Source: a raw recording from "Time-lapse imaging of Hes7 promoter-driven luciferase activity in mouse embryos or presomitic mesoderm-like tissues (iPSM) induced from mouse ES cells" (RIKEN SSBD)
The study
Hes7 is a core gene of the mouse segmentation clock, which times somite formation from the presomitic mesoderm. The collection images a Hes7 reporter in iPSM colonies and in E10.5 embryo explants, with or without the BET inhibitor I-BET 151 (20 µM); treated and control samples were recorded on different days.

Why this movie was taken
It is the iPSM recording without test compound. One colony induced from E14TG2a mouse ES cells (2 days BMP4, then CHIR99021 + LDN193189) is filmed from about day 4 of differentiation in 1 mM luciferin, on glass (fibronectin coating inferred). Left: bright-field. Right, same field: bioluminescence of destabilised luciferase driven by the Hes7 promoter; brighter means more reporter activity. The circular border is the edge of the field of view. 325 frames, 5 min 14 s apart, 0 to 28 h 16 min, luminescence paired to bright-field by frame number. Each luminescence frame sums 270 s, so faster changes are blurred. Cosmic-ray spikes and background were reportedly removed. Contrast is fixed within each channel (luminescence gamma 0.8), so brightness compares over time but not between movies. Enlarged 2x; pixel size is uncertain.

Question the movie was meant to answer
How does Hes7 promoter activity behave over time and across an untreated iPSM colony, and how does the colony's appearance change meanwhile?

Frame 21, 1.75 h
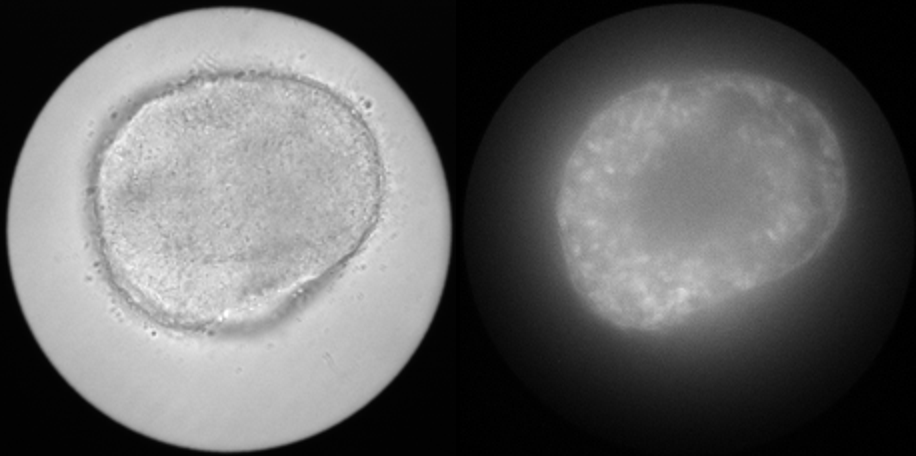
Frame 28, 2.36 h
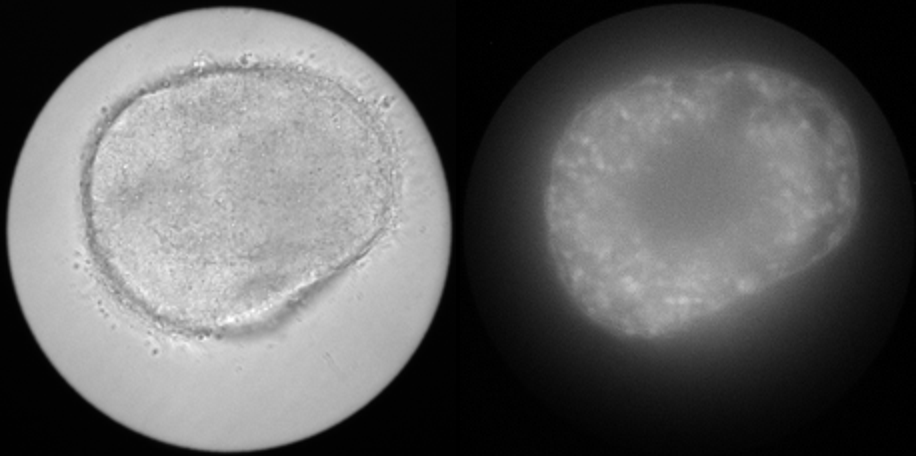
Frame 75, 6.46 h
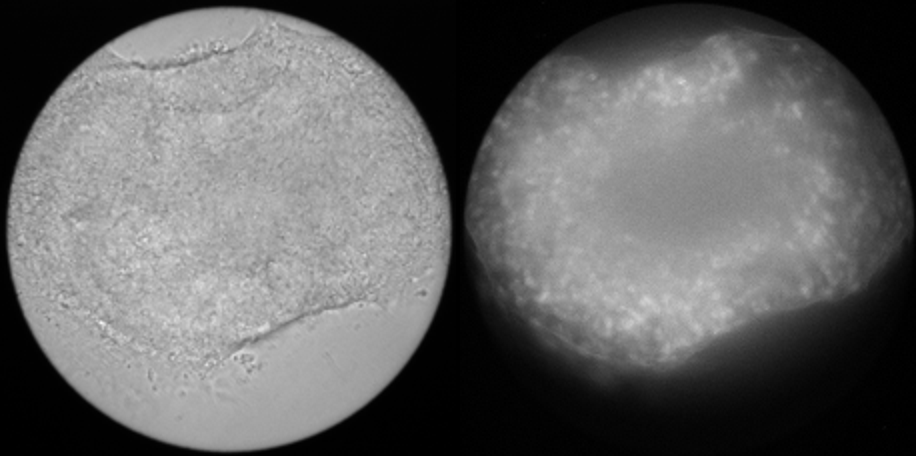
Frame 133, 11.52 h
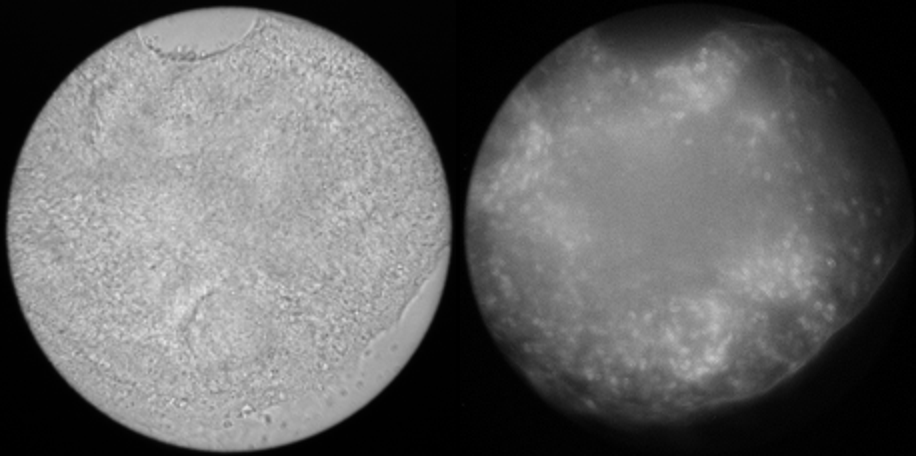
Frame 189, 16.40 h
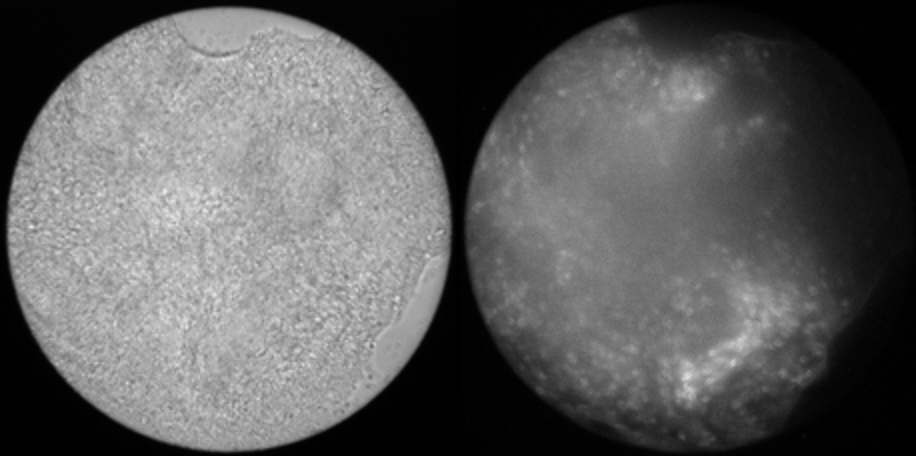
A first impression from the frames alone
The borders of the later silent flank are prefigured hours earlier by persistent dim notches. Seen: a dim gap between the upper-bay domain and the lagging flank is present at 2.4 to 4.0 h and recurs at 4.8, 6.5, 8.0, 9.7 and 10.5 h, through both bright and dim phases. The sharp silence border at 13.7 to 16.4 h lies at about the same place. A second dim pocket on the lower side is visible from about 5.6 h and stays dark to 13.7 h. Inference: the flank may have been a separate, weakly coupled compartment from early on, which would let its delay grow and its cells exit together. The notes treat the sharp border as arising late.

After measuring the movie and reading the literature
Early dim spots do not mark silence's edge
In the one mouse stem-cell colony filmed, two dim spots sit near the side that later falls silent, but the silence sweeps past the upper one and stops well short of the lower one, so they do not mark out its border in advance; whether the cells there were weakly connected was not tested.

First, what could not be tested. Coupling between cells was not measured, there is one untreated colony, and no replicate was offered (N = 1). The I-BET movie starts late and is not comparable.

The first reader proposed that two dim notches prefigure the borders of the flank that later falls silent. The upper notch exists: it is a local minimum in 5 of 5 averages from 1.5 to 13 h, moves with the spreading tissue and stays dim through bright and dark phases. The lower pocket is weak at 5.5-8 h and deep only after 10 h; tracking did not show it to be one persistent piece of tissue.

Neither notch (0 of 2) lies on the border once each place is compared with its own earlier brightness. Raw brightness does step at the upper notch in two of three late windows, but the same step exists before silence. The normalised front comes in from the right margin, passes the upper notch at about 15.5 h and slows about 20 px further in. It crosses in 12 of 12 choices of base and threshold, and in 6 of 6 when following the tissue. Below, the border is about ten arc steps from the pocket, with active tissue between. So silence advances as a front; the flank does not exit together.

Phase was the proposed refutation. Peaks pass from bay to flank over 8.7-10.0 h in one cycle without a large jump, and the phase gradient at the notch is unexceptional (67th-74th percentile; its edge 78th-80th). Three results cut the other way. After blur subtraction, peaks step by 0.26-0.44 h across 5 px at the notch edge in 3 of 3 cycles. The phase gradient is steep (88th-95th percentile) at the actual lower border, though not at the pocket. And the upper front slows near, though not at, the notch. Scattered light can hide a step and blur subtraction can exaggerate one, so a modest local weakness in coupling is not excluded.

Best account: a static dim patch of unknown cause over ordinary iPSM dynamics. The likely source, PMC5869006, reports delayed peripheral phase, one direction becoming dominant and, in gelatin cultures, a focus that shrinks as the periphery appears to differentiate. Passages read do not mention the notches; its figures could not be viewed. Zebrafish cells also slow and arrest with differentiation (PMC11643631). Differentiation of this flank is inferred, not seen.

Verdict: a real dim spot, a border that only appears pinned to it, and no support for a pre-drawn compartment. Low interest.

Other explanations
1. Weakly coupled flank fenced by both notches (first reader): about 6%. For: persistent upper notch; lag between the bay (111,36) and flank (190,81) grows from 0.7 h in the 4 h cycle to 1.1 and 1.4 h in the next two; phase steps at the notch edge after blur subtraction. Against: 0 of 2 notches lies on the normalised border; exit is a moving front; phase gradients at the notches are not exceptional.
2. Flank delimited on its lower side by a real phase discontinuity away from the pocket: about 15%. For: 88th-95th percentile gradient at (178,140). Against: flow tracking is poor there, and a steep phase gradient at a differentiation front would look the same.
3. Notch exits early: about 5%. Against: it kept 0.79 of its earlier level at 10.5-13 h when the flank kept 0.40. Scattered light from neighbours could contribute to this.
4. Fixed optical blemish: about 3%; the dim spot moves with the tissue from (140,52) to (152,37). Local thickness or defocus is not excluded.

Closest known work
Nearest: PMC5869006 (opened, passages). Same: iPSM system, peripheral phase delay, inward shrinkage of the Hes7 focus. Differs: persistent dim patch not discussed in what I read; that descriptive detail, in one colony, is all that is left as new. PMC11643631 (opened, passages): zebrafish PSM cells slow and arrest with differentiation; other species, no spatial pre-pattern. PMC12516320 (opened, keyword passages): iPSM, Cdh2 knockout; nothing on dim patches returned. PMC11165719 and PMC8048467: search abstracts only, not opened.

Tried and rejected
Not runnable here: coupling test, replicate colonies, cell-density or thickness measure, true deconvolution. Raw border position alone was rejected because the static step is present before silence. Flow-advected arcs: trackers differ by up to about 10 px, worst on the lower side, so the front test was repeated in fixed and tissue frames with both trackers. Wide-blur subtraction is a rough scatter test: it can exaggerate phase in dim spots, while unsubtracted data can hide a step. Lower-side peak times change by 0.7 h or more between neighbouring arc positions in some cycles (index 76-84), and the phase lag wraps ambiguously along that path at strong subtraction. Display and averaging: gamma was undone; no saturation was seen in the sampled frames after the first; one-cycle averaging blurs front timing by about 1.2 h either way, and fixed-frame averages blur moving tissue. The source's spike and background removal could not be checked. Processing is unlikely to make a dim patch that moves with tissue, but normalisation amplifies error at dim edges.

